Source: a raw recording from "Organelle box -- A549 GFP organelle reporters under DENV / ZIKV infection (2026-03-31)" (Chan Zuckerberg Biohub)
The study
Live A549 human lung adenocarcinoma cells, each well carrying one GFP-tagged organelle marker, were imaged in 3D every 6 h on a spinning-disk confocal, uninfected or after adding dengue or Zika virus. The collection allows organelles to be compared across conditions.

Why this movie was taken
It is one of several fields from dengue well C4; uninfected fields with the same marker come from wells A4 and B4. Left: GFP-tagged PEX3, a peroxisome marker, as a maximum projection that may not span the cells' whole depth (gamma 0.7; the brightest parts can saturate). Right: one plane of label-free phase reconstructed from brightfield, same field. Scale 0.352 µm per pixel. Four frames, at 0, 6, 12 and 18 h after the first; filming began a few hours after virus was added (exact delay and dose not given). No channel reports which cells are infected. Contrast is fixed; bleaching, drift and focus are uncorrected. Cells can move, divide or detach unseen between frames. Fields of one well may overlap and are not independent replicates. The field was not chosen for what it shows and may be uneventful.

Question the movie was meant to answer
Do the number, brightness or distribution of PEX3-marked peroxisomes, or the cells' shape and number, change over 18 h in a dengue-exposed well, and does any change differ from uninfected wells?

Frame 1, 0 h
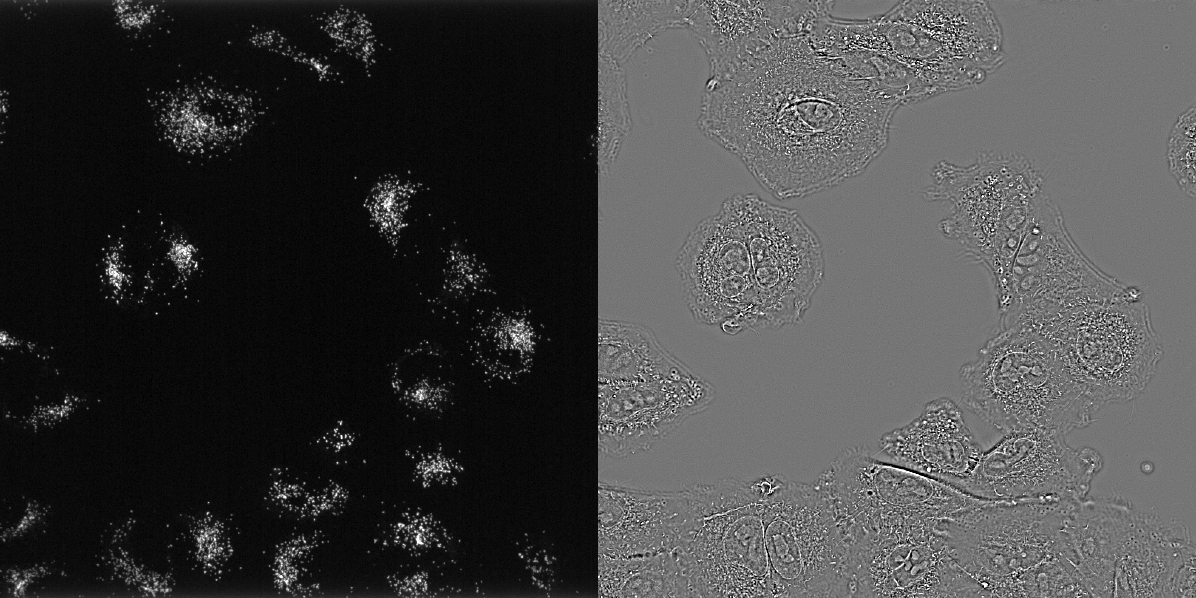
A549 lung epithelial cells carry GFP on PEX3, a peroxisomal membrane protein that, with its partner PEX19, brings other membrane proteins into the organelle. Each GFP spot is therefore a peroxisome, or several too close to resolve. Peroxisomes break down very long-chain fatty acids and hydrogen peroxide, and they host MAVS, an adaptor that helps trigger interferon responses to viral RNA. In other work, cells infected with dengue or Zika virus lost peroxisomes; capsid protein binds PEX19, but for Zika that binding was not needed for the loss (PMC8874546). The experiment asks whether dengue exposure changes peroxisome number or placement here.

At this point the cells look healthy: they are flat, well spread and attached, forming a near-continuous sheet at the bottom of the field and looser islands elsewhere, over a little under 60% of the substrate. Their peroxisomes are plentiful and separate, gathered beside the nucleus and sparse toward the thin margins. In the largest cell, hundreds of spots mass at one end of the nuclear region, probably the usual microtubule-based gathering around the centrosome. A second outline crosses that region, so it may hold two overlapping nuclei. The isolated pair shows two peroxisome clusters, one on each side of a sharp border. Each side also shows two adjoining rounded nuclear profiles, as lobed nuclei, binucleate cells or recently divided cells would.

Virus was added hours ago, but nothing identifies infected cells, so this is a starting point rather than a pre-infection baseline.

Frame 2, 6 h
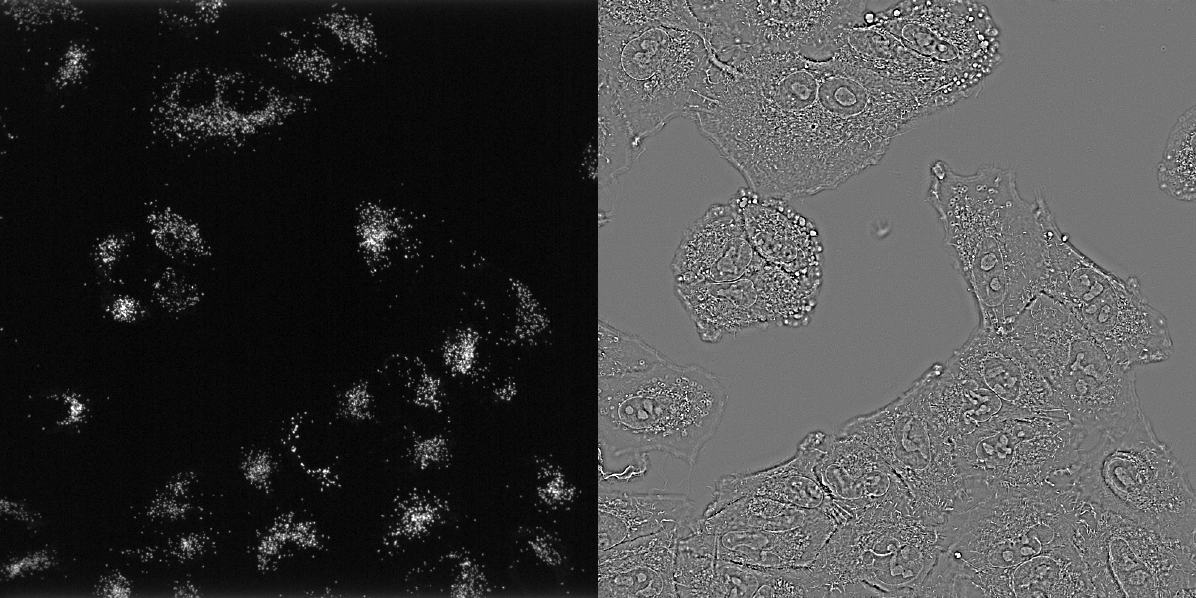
The cells are still spreading, now over about two thirds of the substrate, and most keep abundant peroxisomes, so there is no general PEX3 loss yet. The isolated pair now holds four peroxisome clusters inside almost the same footprint, with sharp new borders between some of the cells. Its total PEX3 signal has changed little, so an existing pool has mostly been shared out. Division of both cells could do this, but four nuclear profiles were already there at 0 h, so nuclear division may have come earlier. Small rounded blebs fringe the free edge of this island and of one cell in the upper sheet. They need not mean infection, since an uninfected island shows them too. On the right, the chain of cells has broadened and merged more fully with the lower sheet; division and migration could both add cells there.

The largest cell shows two nuclei side by side, with a thin rim of peroxisomes around both, a broad mass along one side and no clear border between them, so it is probably binucleate.

One cell in the sheet stands out, with a few unusually bright spots strung in an arc around its nucleus. It is probably the cell nearby at 0 h whose spots were already few and bright, so the pattern likely predates this interval. The spots are brighter than in other cells but look no wider. They may carry more PEX3-GFP each, or be enlargements or clusters too small to resolve. Its infection status is unknown.

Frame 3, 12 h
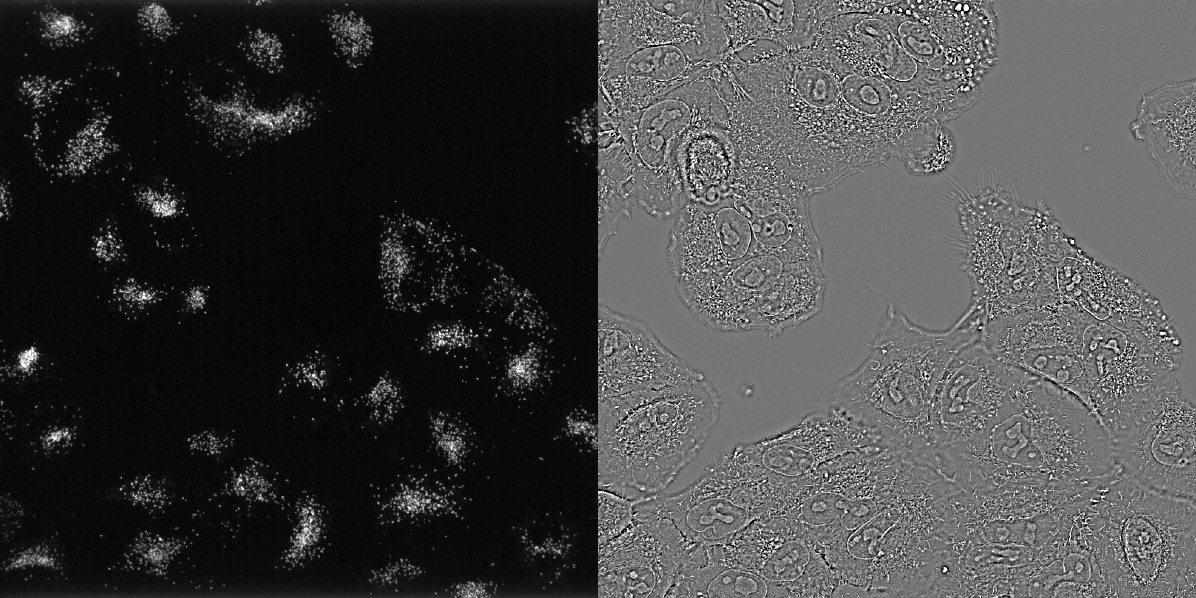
The cells keep expanding and merging into continuous epithelium, and peroxisomes remain plentiful, so 12 h of filming in the dengue-exposed well has brought no obvious general PEX3 loss. The four-cluster island has joined the upper sheet, with four clusters still distinct. The largest cell keeps two side-by-side nuclei, strengthening the binucleate reading, while its peroxisomes have drawn into a tighter band beneath them.

At the upper tip of the lower sheet, the dense cluster has given way to peroxisomes spread around nucleus-sized gaps. Thin fibres fringe the edge there, probably left as the cell retracted and reshaped; cells exchanging places could also contribute.

The bright-arc cell can no longer be identified. It may have moved, divided or rearranged its peroxisomes, so its pattern cannot be called a progressive loss.

A rounded, granular cell now sits where island and sheet meet, and a small rounded body with little PEX3 signal sits beside the largest cell. Division, detachment or death could explain either, and neither can be assigned to infection.

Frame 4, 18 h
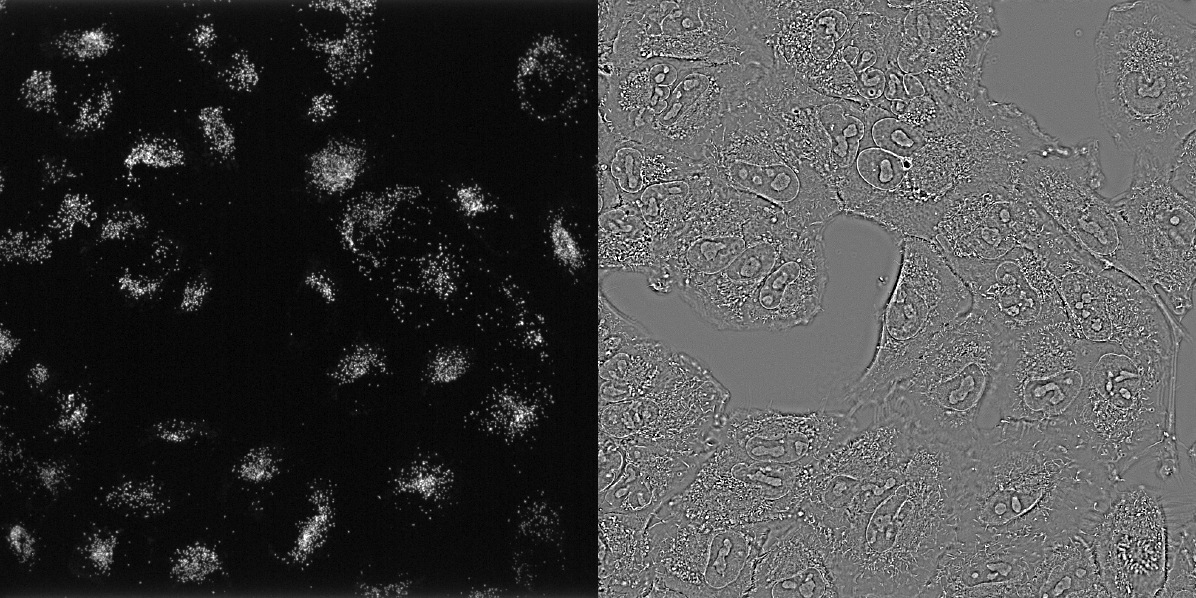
The cells have joined the upper and lower sheets across much of the former gap, enclosing a bay of bare substrate and covering about nine tenths of the field. Migration and spreading probably drove this, and the field also holds more separate PEX3 clusters, consistent with division as well as cells moving in.

Nearly all the cells keep abundant peroxisomes. Near the junction, some still scatter theirs loosely around nucleus-sized gaps, while neighbours hold compact clusters, so the variation is cell to cell. The largest cell has probably moved into the bridge, some 35 µm away: two adjacent nuclei lie beside one broad, rounded peroxisome mass, replacing the earlier band and suggesting the pool was mostly repositioned, though a partial loss cannot be excluded.

The rounded granular cell and small rounded body are gone from their earlier sites; respreading, division or detachment remain possible. At lower right a raised cell holds short, dense rods packed in a rosette, with no nuclear outline or nucleoli. These are probably condensed chromosomes, so this cell is probably in early mitosis, although nuclear breakdown in a dying cell could look similar. Its peroxisomes lie outside the rosette and are faint. Spots at this site were already dimmer than average in earlier frames and their total signal has hardly changed, so the faintness is not evidence of loss; rounding may also lift peroxisomes out of the projection.

Over 18 h, then, this field shows growth without obvious widespread peroxisome loss or cell death. Subtler dengue effects would need counts in cells known to be infected.

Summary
A549 cells use peroxisomes for lipid and peroxide metabolism and as a platform for antiviral signalling through MAVS. PEX3-GFP marks the membranes of these organelles. At 0 h the cells formed separate islands and a lower sheet, with most peroxisomes massed beside the nuclei, probably through microtubule-based positioning. By 6 h an isolated pair held four peroxisome clusters within almost the same footprint, its total signal little changed. Four nuclear profiles were already present at 0 h, so nuclear division may have come before filming. The largest cell showed two nuclei, and one sheet cell carried only a few bright spots. By 12 h the island had joined the upper sheet, while cells at the tip of the lower sheet had loosely scattered peroxisomes, their total signal about unchanged. By 18 h spreading, migration and probably division had bridged the upper and lower sheets around a bay of bare substrate. More separate clusters were present, and most cells kept plentiful peroxisomes. One raised cell was probably in mitosis; the fate of the other rounded cells, and all infection status, is unknown.

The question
The movie answers this partly. Coverage rose from about 58% to 92% of the field and separate PEX3 clusters from about 25 to 38, so the cells spread and almost certainly increased in number. Detected spots rose by about half, in step with the clusters (near 57 per cluster throughout), and median spot brightness stayed within about 10%. Crowded spots are undercounted, so small changes could be missed. Distribution varied among cells: the largest cell's pool went from a mass at one end (0 h) to a broad mass along both nuclei (6 h), a tight band (12 h) and probably a rounded mass (18 h), while some neighbours scattered theirs (12 and 18 h).

Three fields from the two uninfected wells behaved much alike: coverage reached 91 to 96%, spots rose by about 40 to 100%, and brightness was steady. Two other fields of the dengue well also kept their spot brightness, with spots up by 20 to 35%. Spot gain therefore tended to be smaller in the dengue well, but the fields started at different densities, so this is not evidence of peroxisome loss. Edge blebs and dim, rounded dividing cells also occur without virus. No dengue effect is apparent at the field level. One confined to a few infected cells could be hidden, because infected cells are unmarked, there is no pre-exposure frame, and fields are not independent replicates.

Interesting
1. The probable binucleate cell kept one shared peroxisome pool, reshaped between 0 and 12 h with little change in total signal. This could reflect clustered centrosomes organising one microtubule array. I am fairly confident of the two nuclei at 6 and 12 h, less so of the cell's identity at 18 h. Frequent imaging with centrosome and microtubule labels would test it.

2. The four clusters in the island at 6 h differed about threefold in total PEX3 signal, and one sheet cell had few, bright spots at both 0 and 6 h. In other mammalian cells peroxisomes gather at the spindle poles and are thought to be shared equally (PMC2633614), so if these are sisters, inheritance may have been uneven, or fission may lag in some cells; depth and variable tagging could also explain it. Confidence is low. Lineage tracking in 3D, with DRP1 or PEX11β perturbation and viral RNA staining, could separate these.

3. The bay at 18 h has two kinds of edge. The island and the cells at its left bulge into it with thin, convex margins, while the new bridge and the thick-edged cell facing the island form smooth concave or straight margins. In other epithelia, convex edges tend to crawl by lamellipodia and concave ones to contract like a purse string (PMC12527913), so both may act here. The shapes are clear, the mechanism a guess. Actin and myosin imaging, edge laser cuts and myosin inhibition would test it.

